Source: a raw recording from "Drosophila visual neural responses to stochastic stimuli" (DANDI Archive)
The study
The authors alter ion channel expression in single cell types of the fly's motion-detection circuit and ask how the timing of excitatory and inhibitory inputs relates to the speed tuning of motion detection. Mi1 neurons of the medulla give excitatory input to T4, the direction-selective cells for light edges.

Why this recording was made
It is one of many two-photon recordings of Mi1, from control flies and from flies with a dominant-negative Shaker potassium channel in Mi1. This is a living female of the second kind (Mi1_GC6f_ShDN). The single panel shows GCaMP6f fluorescence in Mi1, brighter when calcium rises; excitation 930 nm. Visual stimuli were used, but what was shown during this clip, and when, is not stored. The clip is an excerpt of 59.69 s (raw frames 2845-3624 of 10105), 4 frames averaged into one, about 0.31 s apart if the stated 13 Hz is right (the series header says 3 Hz). Fixed contrast, 1 px smoothing, enlarged 2x; frames apparently already motion-corrected, so black margins and jumps may occur. Horizontal stripes or uniform flicker are probably stray stimulus light. Scale not recorded; orientation uncertain.

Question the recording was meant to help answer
What are the calcium dynamics of Mi1 during visual stimulation when its Shaker channel function is altered, compared with controls?

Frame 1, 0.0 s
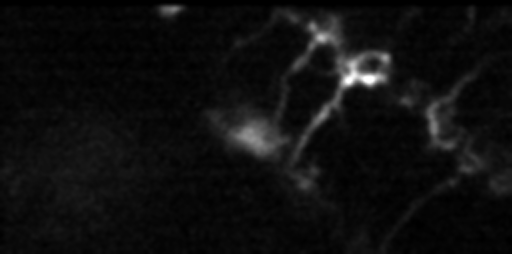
These are Mi1 neurons in the fly's medulla, normally one per visual column, each linking its layers with a slender neurite that carries arbors at several depths. In other work, L1 releases less glutamate when light increases. This relieves inhibition through glutamate-gated chloride channels, so Mi1 depolarizes, mostly in graded fashion. Voltage-gated calcium entry then drives acetylcholine release onto T4 dendrites in layer M10. Shaker normally passes a fast, inactivating potassium current that opposes depolarization. Dominant-negative subunits should join the native channels and weaken that current, perhaps making Mi1's responses larger or longer and so shifting the timing of excitation to T4. GCaMP6f follows the calcium step, but more slowly than voltage.

Here several Mi1 processes cross the plane, thin neurites joining thicker, knotted arbors where synapses are probably concentrated. One arbor curls into a nearly closed loop with two very bright swellings on one side, while a C-shaped arbor on a neighbouring, probably separate cell is much dimmer. That contrast could mean higher calcium in the loop, but more indicator, a thicker process or better focus would look the same. The layers cannot be assigned with certainty, and this frame alone sets no calcium baseline; only changes over time can show activity.

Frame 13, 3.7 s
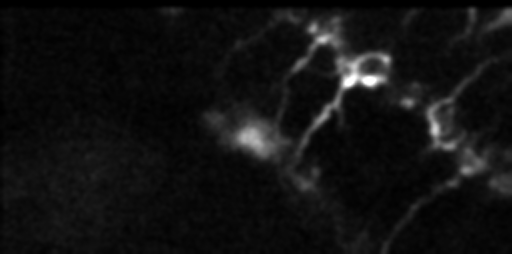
The Mi1 arbors away from the loop are starting a calcium rise, probably because the display facing the fly has changed. The C-shaped arbor stays level for about three seconds, then brightens by roughly half between 3.1 and 3.7 s. The small arbor beside the loop, the knotted arbor below the C and the processes at the field's edge beyond it brighten with it. Faint background stripes, probably stray stimulus light, disappear at about 3.1 s and the background brightens briefly at 3.4 s, just before the arbors peak. A light increment would make L1 release less glutamate and let Mi1 depolarize, so calcium channels open in several neighbouring columns together.

The C brightens without changing shape, which favours calcium over a change of focal depth. The faint processes near the edge probably become visible because their calcium rises too. The loop hardly changes, although its swellings are at display saturation and could hide a rise. A compact structure at the upper edge fades smoothly over the first three seconds while its neighbours stay put, as calcium clearance in another cell would produce. Weakened Shaker current might enlarge such a rise, but there is no control here to compare.

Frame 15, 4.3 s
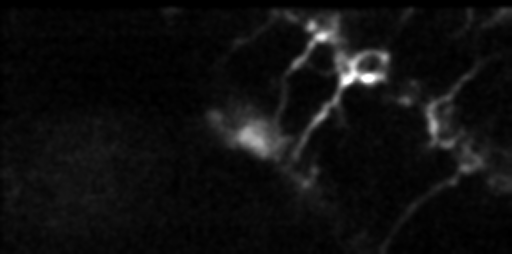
Calcium in the C-shaped Mi1 arbor and its neighbours is already falling back, probably because the light reaching these columns has dimmed. Between 3.7 and 4.3 s the C loses about a fifth of its signal, and the small arbor beside the loop, the knotted arbor below the C and the processes beyond it dim together. The stray background light drops to about half at 4.0 s and stays low at 4.3 s. A fall within about 0.6 s suits GCaMP6f after a brief depolarization, as calcium entry stops and pumps and buffers take over.

The C and the loop keep their shapes, so there is no need to invoke a change of focal depth. Across the loop another arbor's swelling brightens by nearly a fifth over the same interval. That opposite change could be a column seeing a different part of the stimulus, or a small local focus difference. The episode is too short and the frames too widely spaced to give a decay time for judging weakened Shaker.

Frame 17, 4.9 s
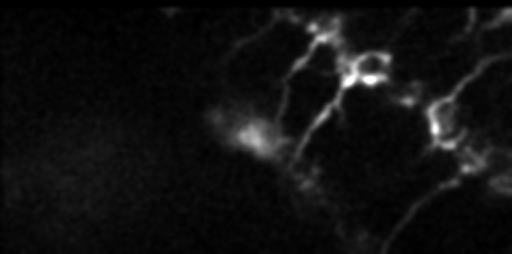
The C-shaped Mi1 arbor makes a second, larger calcium rise, probably in answer to another brightening of the stimulus. It is steady from 4.3 to 4.6 s, then gains about half its signal by 4.9 s. The stray background light doubles at 4.6 s, one frame earlier, the order expected if a light increment depolarizes Mi1 and calcium follows. The C's neurite becomes traceable to the edge of the field, and the small arbor beside the loop, the knotted arbor below and the processes beyond the C brighten too, all consistent with calcium filling dim branches.

The C's outline does not change and the loop stays constant, so the medulla has not visibly moved to another depth. The swelling across the loop dims as the C rises, the reverse of the last interval. Two such opposed changes could mean that its column sees other light, but they are small and could also be noise. With the indicator averaging over about 0.3 s, the effect of weakened Shaker current on the rise still cannot be judged.

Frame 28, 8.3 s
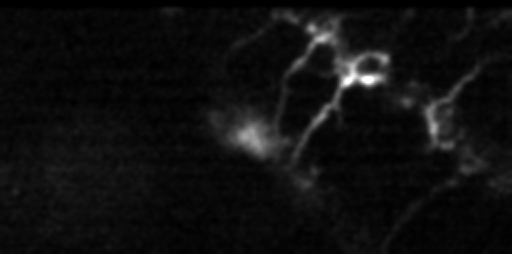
The Mi1 cell with the C-shaped arbor is losing calcium because the varying stimulus has probably stopped. From 4.9 to 7.7 s its signal stays high, dipping at 5.8 s one frame after a dim moment in the stray light and then recovering. It falls by about a third between 7.7 and 8.3 s. The small arbor beside the loop, the C's neurite and the processes near the field's edge fade together.

Background stripes reappear at 8.0 s, and from then the stray light stops fluctuating. Its average level hardly differs, so the stripes more probably mark a steady display than darkness. Mi1 would then lack the light increments that keep depolarizing it, calcium entry would fall, and pumps would clear the rest.

Stray light can only add signal, so it cannot cause the dimming. The C keeps its outline, and the loop and the neurites across it hardly change, so a focus shift is unlikely. The arbors stayed high for nearly five seconds after the stripes vanished, but one cycle without a control does not reveal a Shaker effect.

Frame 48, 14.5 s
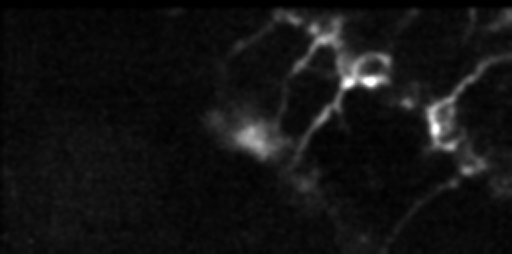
The Mi1 cell with the C-shaped arbor rests at low calcium while the display is steady, then responds when it starts to vary again. The C fades from 8.3 to about 11.4 s, when it has lost a further third, and begins to recover by 13.2 s. It brightens most between 13.8 and 14.5 s, when its neurite again reaches the edge of the field.

The stripes last until about 12.9 s and vanish as the recovery begins, and the stray light jumps at 14.2 s, just as the steep rise starts. This is the second time that the arbor has risen with a change from a striped to a fluctuating background, ten seconds after the first. Light increments depolarizing Mi1 and opening its calcium channels explain both.

The C keeps its shape through the fall and rise while the loop changes only a few per cent, so focus contributes little. The knotted arbor below strengthens while the C is dimmest, so it may belong to another cell or carry a different baseline. The slow fade could include tonic repolarization as well as clearance, so it is not a clean measure of Mi1 kinetics under weakened Shaker.

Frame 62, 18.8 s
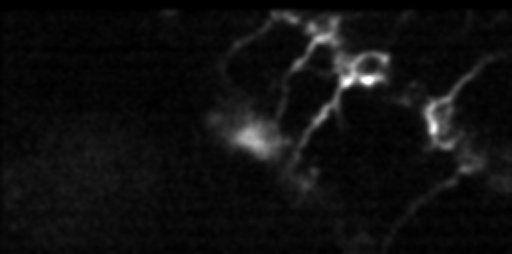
The Mi1 cell with the C-shaped arbor reaches its strongest calcium signal so far, then relaxes when the varying stimulus ends. The C stays high and climbs to a peak at 16.9 s, about a quarter above its 14.5 s level, with its brightest segment at the display limit, so the true peak is larger. It has lost about a third by 18.2 s. Stripes return and the stray light steadies at 17.8 s, so calcium falls as Mi1 probably repolarizes.

The small arbor beside the loop shows the link to light most clearly. It is bright to 15.7 s, drops by over a third at 16.0 s when the stray light dims, then doubles to its own peak at 16.9 s after the light recovers. By 18.8 s it has nearly disappeared. The processes beyond the C dip and recover with it. The C itself dips less, so its calcium may integrate over longer, or its column may see a slightly different light pattern.

The loop and the C's outline stay constant, so focus explains little. The sustained response follows a continuing stimulus, so its length cannot be credited to weakened Shaker current.

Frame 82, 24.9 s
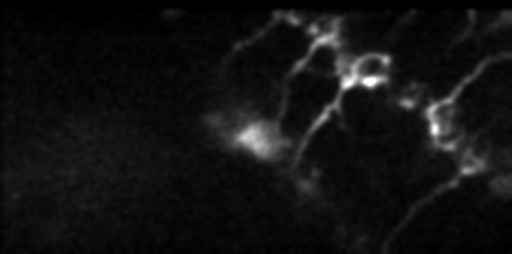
The Mi1 cell with the C-shaped arbor passes through another resting phase and then responds in two steps to the returning stimulus. The C falls to its minimum by 20.3 to 20.9 s, then drifts up unevenly while the striped, steady background lasts. At 23.1 s the stripes vanish, and the C, the small arbor beside the loop, the knotted arbor and the edge processes all rise together. They then sag for about a second and a half while the stray light stays low, and rise strongly by 24.9 s as the light returns.

The late recovery is therefore probably not a late start. Mi1 seems to respond when the display changes, lose calcium while the light is dim, and depolarize again with the next increment. The timing is nearly shared by the C and the small arbor, so no compartment clearly leads.

Onsets of the varying background have now come near 3.1, 13.2 and 23.1 s, ten seconds apart, and the arbors rise at each. Rhythmic body movement would not be expected to track the stray light so closely, and the C's shape is unchanged. No control responds beside it, so a Shaker effect cannot be read.

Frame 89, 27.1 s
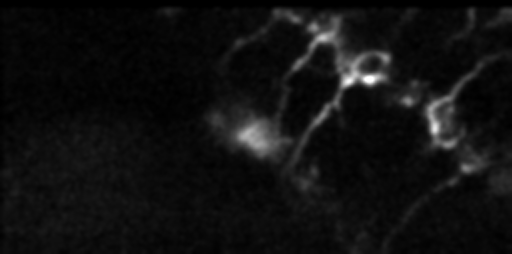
The Mi1 cell with the C-shaped arbor holds its raised calcium while the stimulus keeps varying, with a modest dip at the end. The C stays high to 26.5 s, then loses nearly a fifth by 27.1 s, and its neurite weakens too. The small arbor beside the loop makes its own dip at 25.8 to 26.2 s, after the stray light dims, and recovers by 26.5 s. The background is still unstriped and fluctuating, so the stimulus epoch has probably not ended and the late dip is more likely a fluctuation within the response than its close.

Partial repolarization, with calcium cleared between light increments, would produce such dips in a graded neuron without any change of shape, and the C keeps its outline. The dim moment in the stray light does not account for every part of it, since the C itself barely falls at 25.8 s. The neurites across the loop vary only slightly, too little to show a tilt of the tissue. A dip of this size gives no decay time under weakened Shaker.

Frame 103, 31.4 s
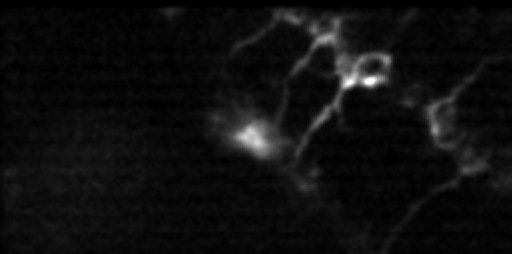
The Mi1 cell with the C-shaped arbor now returns to low calcium, and the fall coincides with the end of the varying stimulus. The C is still bright at 28.0 s, when the background stripes return, loses about a third by 29.2 s and declines slowly to about half by 31.4 s. Its neurite weakens with it, the small arbor beside the loop falls to about half, and processes beyond the C fade.

Three bright phases have now ended near 7.7, 17.2 and 28.0 s, each within about a second of the stripes' return. Each unstriped, fluctuating period has lasted close to five seconds, with five seconds of steady light between. Stimulus-driven depolarization followed by calcium clearance is therefore the best explanation.

The curved neurite across the loop varies from frame to frame, but it does not consistently brighten as the C dims, and the loop and the C's outline are unchanged. Focus therefore adds little. The initial fall reflects calcium clearance, indicator unbinding and any lingering depolarization together, so no Shaker effect can be read from it.

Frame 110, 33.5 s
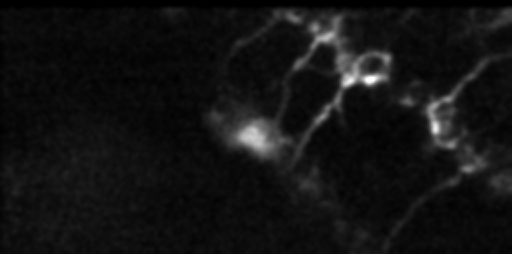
The Mi1 cell with the C-shaped arbor enters a fourth bright phase, again as the varying stimulus returns. It rests at its lowest level to about 32.0 s and rises by about half between 32.9 and 33.5 s, with the first large step at 33.2 s. The small arbor beside the loop and the knotted arbor below rise with it, the C's upper neurite again reaches the field's edge, and processes beyond it return.

The stray light brightens at 32.9 s and the stripes are gone by 33.2 s, so the order is light first, calcium within about a third of a second. A light increment relieving L1's inhibition of Mi1 would do this, and the responding arbors probably lie in columns that look at the display. Stripe offsets have now come near 3.1, 13.2, 23.1 and 33.2 s.

The loop and its stem rise by only a few per cent and no arbor moves to a new shape, so calcium explains the change better than focus. Frame averaging and the slow indicator still blur the onset, so it does not give Mi1 kinetics under weakened Shaker.

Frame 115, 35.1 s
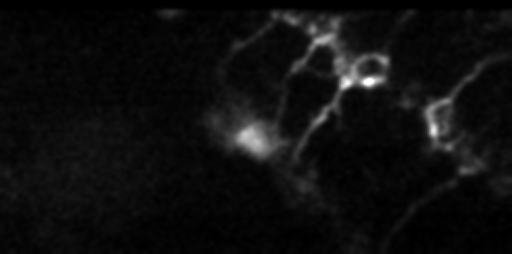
The Mi1 cell with the C-shaped arbor only partly keeps its first calcium peak, probably because the light on these columns has dimmed. The C loses about a seventh by 34.2 s, then stays nearly level to 35.1 s, its neurite still visible to the field's edge. The small arbor beside the loop and the knotted arbor below lose about a third, and the processes near the edge fade more. The stray light halves between 33.5 and 34.2 s and stays fairly low afterward.

A peak settling to a lower level suits Mi1 responding most strongly to a light increment and then relaxing as calcium is cleared. The small and knotted arbors may show it more because less steady signal underlies them, or because their columns saw a larger drop.

The C's shape and the loop are unchanged, so a slanted focal plane is not needed. The relaxation reflects both the changing light and the cell's own adaptation, so it gives no reliable decay rate under weakened Shaker.

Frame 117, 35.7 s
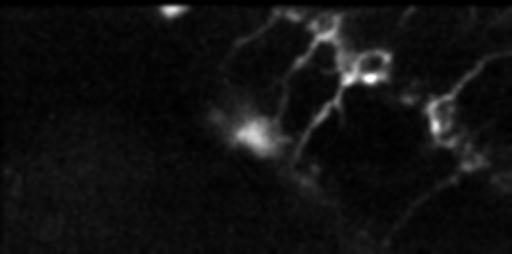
A separate labelled cell at the upper edge of the field, well away from the Mi1 arbors, abruptly brightens, probably through a large calcium rise. The compact structure was already in view, dim and with the same outline. Its signal rises more than fourfold by 35.4 s and about sixfold by 35.7 s, while the thin neurite beside it stays where it was. Movement bringing it into view would be expected to change its shape or shift its neighbours, so calcium entry is the better explanation. It could be a process or cell body of another Mi1 whose column sees a different part of the stimulus, or spontaneous activity in an unhealthy or differently connected cell; the cut edge hides which.

The C-shaped arbor does not share this event. It dips at 35.4 s and recovers by 35.7 s, and the stray light is also at its dimmest at 35.4 s, so the dip is probably an ordinary response to light. There is thus no sign of one common signal across the field, and nothing here bears on weakened Shaker.

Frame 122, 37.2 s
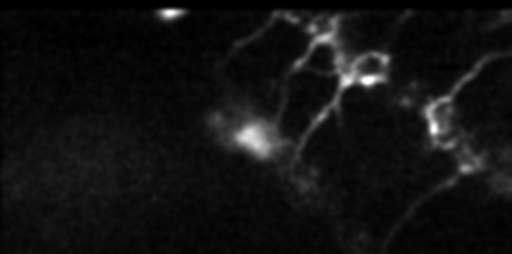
The Mi1 cell with the C-shaped arbor strengthens again within its fourth bright phase, most likely through renewed calcium entry. Its brightest limb and upper neurite rise by about a quarter from 35.7 to 36.9 s. The small arbor beside the loop and the knotted arbor below rise as well, and faint processes near the field's edge return. The stray light is high at 36.6 and 36.9 s, so another light increment probably drives the rise. The background is still unstriped, so the stimulus epoch continues after nearly four seconds.

Maintained depolarization, with calcium entry balancing clearance between increments, could produce this plateau, and weakened Shaker current might favour it, although a continuing stimulus is enough. The C keeps its outline and the loop changes little, so focus is not needed.

The structure at the upper edge remains very bright, partly at display saturation. A step that holds for about 1.5 s while the light fluctuates is unlike the graded signal in the C, so that cell is probably not following the same light.

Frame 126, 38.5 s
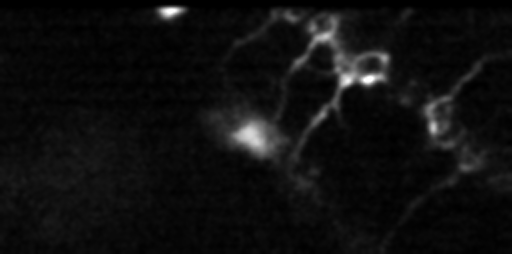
The Mi1 cell with the C-shaped arbor is losing calcium as its fourth stimulus epoch ends. Its signal holds to 37.5 s, slips at 37.8 s and then falls by over a third to 38.5 s, when the upper neurite and lower hook are weak. The small arbor beside the loop, the knotted arbor below and the edge processes fall over the same frames. The stripes return at 38.2 s, and the stray light becomes steady. Bright phases have now ended near 7.7, 17.2, 28.0 and 37.5 s.

Without further light increments Mi1 would repolarize, calcium entry would drop and clearance would dominate. The slip at 37.8 s precedes the clear stripes by one frame, which may simply be the frame in which the display changed.

The C's outline and the loop stay constant, so the fall is not a shift in focus. The structure at the upper edge keeps its full brightness through the transition, so its calcium is independent of the stimulus that controls the C. Half of the C's loss takes only about a third of a second, too few frames for a clean decay under weakened Shaker.

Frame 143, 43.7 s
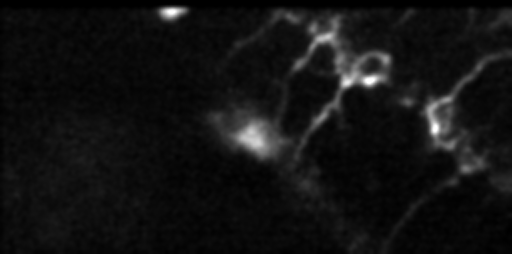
The Mi1 cell with the C-shaped arbor completes a fourth resting phase and responds to a fifth stimulus epoch. The C fades to its minimum at about 40.6 s while keeping its outline, creeps up by 42.8 s and gains about two-fifths between 43.1 and 43.7 s. The stripes disappear at 43.1 s and the stray light is strong at 43.7 s, so the main rise again follows the display. The earlier creep, under steady light, may be a slow return of resting calcium after the preceding response.

The small arbor beside the loop brightens by more than half from its resting level, and processes return near the field's edge. The knotted arbor below gains less and the loop still less, so different Mi1 cells or compartments vary widely in how strongly they respond. Columns looking away from the display would be one reason.

The structure at the upper edge stays bright for this whole interval, through five seconds of steady light and the new onset. Such a plateau suggests prolonged depolarization or poor calcium control in that one cell rather than a visual response. Neither behaviour isolates an effect of weakened Shaker.

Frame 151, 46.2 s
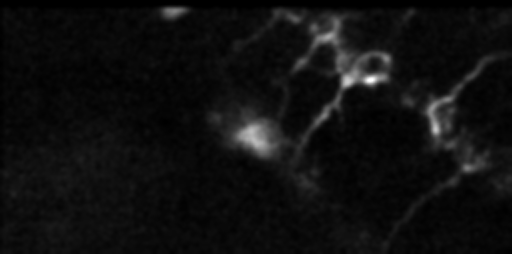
The Mi1 cell with the C-shaped arbor holds its fifth bright phase for about a second and a half and then dips, probably through a fluctuation in its calcium. The C peaks at 44.0 s, stays high to 44.9 s and loses nearly a third by 46.2 s, and the processes near the field's edge and its lower hook weaken. The background is still unstriped, so the stimulus epoch is probably not over, and earlier epochs would predict an end near 48 s. The stray light shows no drop to match, so this dip could reflect light local to these columns, or adaptation.

The C's outline and the loop are unchanged, which argues against focus.

The upper-edge structure now loses its calcium. After almost ten seconds at a high level it begins to fall at 45.2 s and has halved by about 46.2 s, keeping its outline. A smooth decline with still neighbours suits clearance after a long depolarization. It happens in mid-epoch, so it neither begins nor ends with the stimulus that drives the C.

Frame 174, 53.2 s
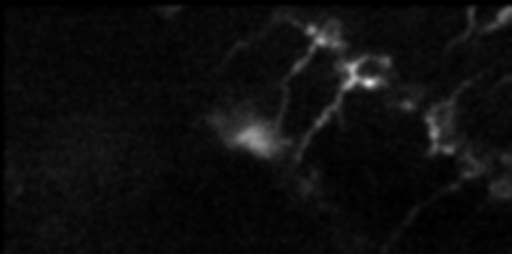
The Mi1 cell with the C-shaped arbor recovers, then loses calcium as the fifth stimulus epoch ends, before the medulla moves to another focal depth. The C is bright again at 46.8 to 47.4 s. The stripes return at 48.0 to 48.3 s, and the C nearly halves between 47.7 and 49.2 s, as in earlier cycles, so reduced calcium entry and continuing clearance explain that part.

The slower fade to 52.0 s is less certain. The C gradually changes shape, and the loop, its stem and the arbors across it also dim slightly, so a slow drift in depth probably adds to any further fall in calcium. The upper-edge structure meanwhile returns to its dim level by about 49.5 s.

From 52.9 s the arbors are redrawn: the loop's base becomes a branched junction, the C turns beaded, and processes strengthen at the field's edge. Calcium cannot reshape arbors this way. The stripes also vanish at 53.2 s, and the C and small arbor brighten in that frame despite poorer focus, so a sixth response has probably begun on time. The shift hides its size and any Shaker effect on it.

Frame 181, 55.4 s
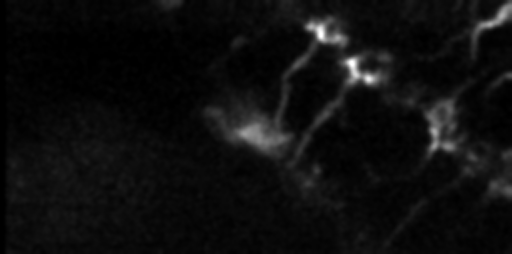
The Mi1 cells are probably giving a sixth response to the stimulus while the medulla drifts to a new focal depth. The stripes vanished at 53.2 s and remain absent. The C-shaped arbor stays above its previous resting level throughout, fluctuating and climbing further by 55.1 s, one frame after the stray light begins to rise. The small arbor fluctuates in step with neither. Processes at the field's edge beyond the C become several times brighter than in the steady period. This fits depolarization and calcium entry beginning on the ten-second rhythm.

Shapes change continuously, however. The loop's rim fades, its branched base grows into a bright swelling, the arbor across the loop sharpens, and the stem's side twig disappears. The loop looks less like its first frames than it did at 53.2 s, so the tissue is moving to a depth not seen before. Signals on both sides therefore mix calcium with focus.

The response is late for neither reason; its onset is on time, but its amplitude and kinetics under weakened Shaker are unreadable.

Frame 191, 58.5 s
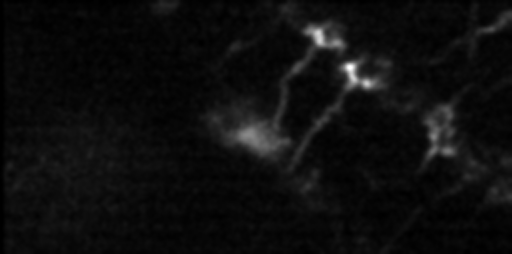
The Mi1 cell with the C-shaped arbor keeps its raised calcium for about two more seconds and then loses some of it as the stimulus ends. The C dips at 55.7 s, recovers, holds to 57.2 s and has lost about a quarter by 58.2 s. The small arbor beside the loop and the bright processes at the field's edge fall over the same second, the latter by about half. The stripes return at 58.2 s, and the stray light is dim at 57.5 and 57.8 s, just as the decline starts. Fewer light increments, repolarization and calcium clearance would explain it, on the same ten-second rhythm as before.

The tissue's drift has mostly slowed by about 56.6 s, so focus explains less of this fall than of the changes before it. It has left the C as an open ladder of strands in a plane different from earlier. The curved process beyond the C thins early, and the knotted arbor below weakens gradually, so some drift persists.

The loop's swellings and the long neurites beside them change much less than the C. The shallow, partly defocused fall cannot measure the effect of weakened Shaker.

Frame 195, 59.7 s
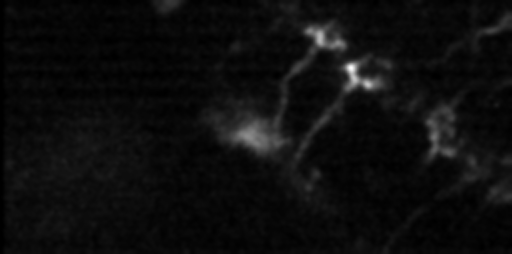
The Mi1 cell with the C-shaped arbor stays in its resting phase as the clip ends, probably with low calcium entry under a steady display. The C keeps its open ladder of strands and dims by about a sixth from 58.5 to 59.7 s, as slow clearance after the last response would produce. The small arbor beside the loop is back at its resting level. The background stripes persist and the stray light is steady, so no new light increment is expected to depolarize these cells, and the ten-second rhythm would place the next one near 63 s.

The loop's two swellings and the long neurites beside them dim only slightly. The swellings are now below the display limit, so this is a real near-constancy and not clipping. The field still sits at the depth reached after the recent shift, and the C is compared with a different plane from the one before 53 s.

The ending therefore agrees with earlier rests, but it does not show whether weakened Shaker alters how far Mi1 relaxes.

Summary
Mi1 neurons carry light-increment signals through the medulla: in other work, reduced glutamate release from L1 lets Mi1 depolarize, with GABA-gated channels also contributing to ON responses [PMC6845231]. Calcium then enters, and acetylcholine probably excites T4 [PMC5435463]. Shaker current normally opposes depolarization.

Here the Mi1 cell with the C-shaped arbor alternated between low and high calcium every ten seconds. The stray light shows why: five-second periods with faint stripes and steady background alternated with five-second periods without stripes, when the background fluctuated. The C rose as each fluctuating period began (about 3.1, 13.2, 23.1, 33.2 and 43.1 s) and fell when it ended (about 8.0, 17.8, 28.0, 38.2 and 48.0 s). Before the late shift its signal averaged nearly 80% higher in the fluctuating periods. The small arbor beside the loop and processes at the field's edge responded similarly; the looped arbor and its stem changed by only about 7%, although the loop's swellings were saturated for most of the clip.

The C's shape was almost identical in the two states, and no arbor systematically changed in the opposite direction, so focus explains little before about 49 s. The loop dimmed slowly, perhaps by bleaching or drift. From 52.9 s a real shift in depth redrew the arbors, but a sixth response still began on time.

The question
The movie answers part of it. Some Mi1 arbors in this Shaker-altered fly keep raised, fluctuating calcium throughout a varying stimulus and relax when it stops. Within the fluctuating periods a brighter moment in the stray light was followed about 0.3 s later by a rise in the C (correlation 0.55, 60 frames), as expected of an ON cell; the loop showed no such link. The C usually lost half of its raised signal within about a second of the stripes' return.

It does not show how altered Shaker function changes these dynamics. A control clip with the same cycle contains arbors that rise by a similar amount (about 50 to 80%) and relax in about a second, while another Shaker-altered fly's clip shows almost no cyclic change. Such spread, unknown stimulus content, saturation and 0.3 s frames prevent any amplitude, latency or decay being assigned to Shaker.

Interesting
1. The C rises although the mean stray light hardly differs between the two states; only its fluctuation does. Mi1 may rectify, letting increments add more calcium than decrements remove. Moderate confidence in the link to light, low in the mechanism; test with a photodiode trace and matched light and dark steps.

2. Neighbouring arbors responded very differently. Their columns may look at different parts of the display, or the cells may differ in health or expression. Low confidence; map receptive fields with a local spot while imaging several depths.

3. A compact structure at the upper edge brightened about sixfold at 35.4 to 35.7 s, stayed high for nearly ten seconds and decayed over several seconds, ignoring the stimulus cycle. It kept its outline, so a prolonged calcium rise in one cell is more likely than movement. Moderate confidence in calcium, none in its cause; image the whole structure with a calcium-insensitive red marker.

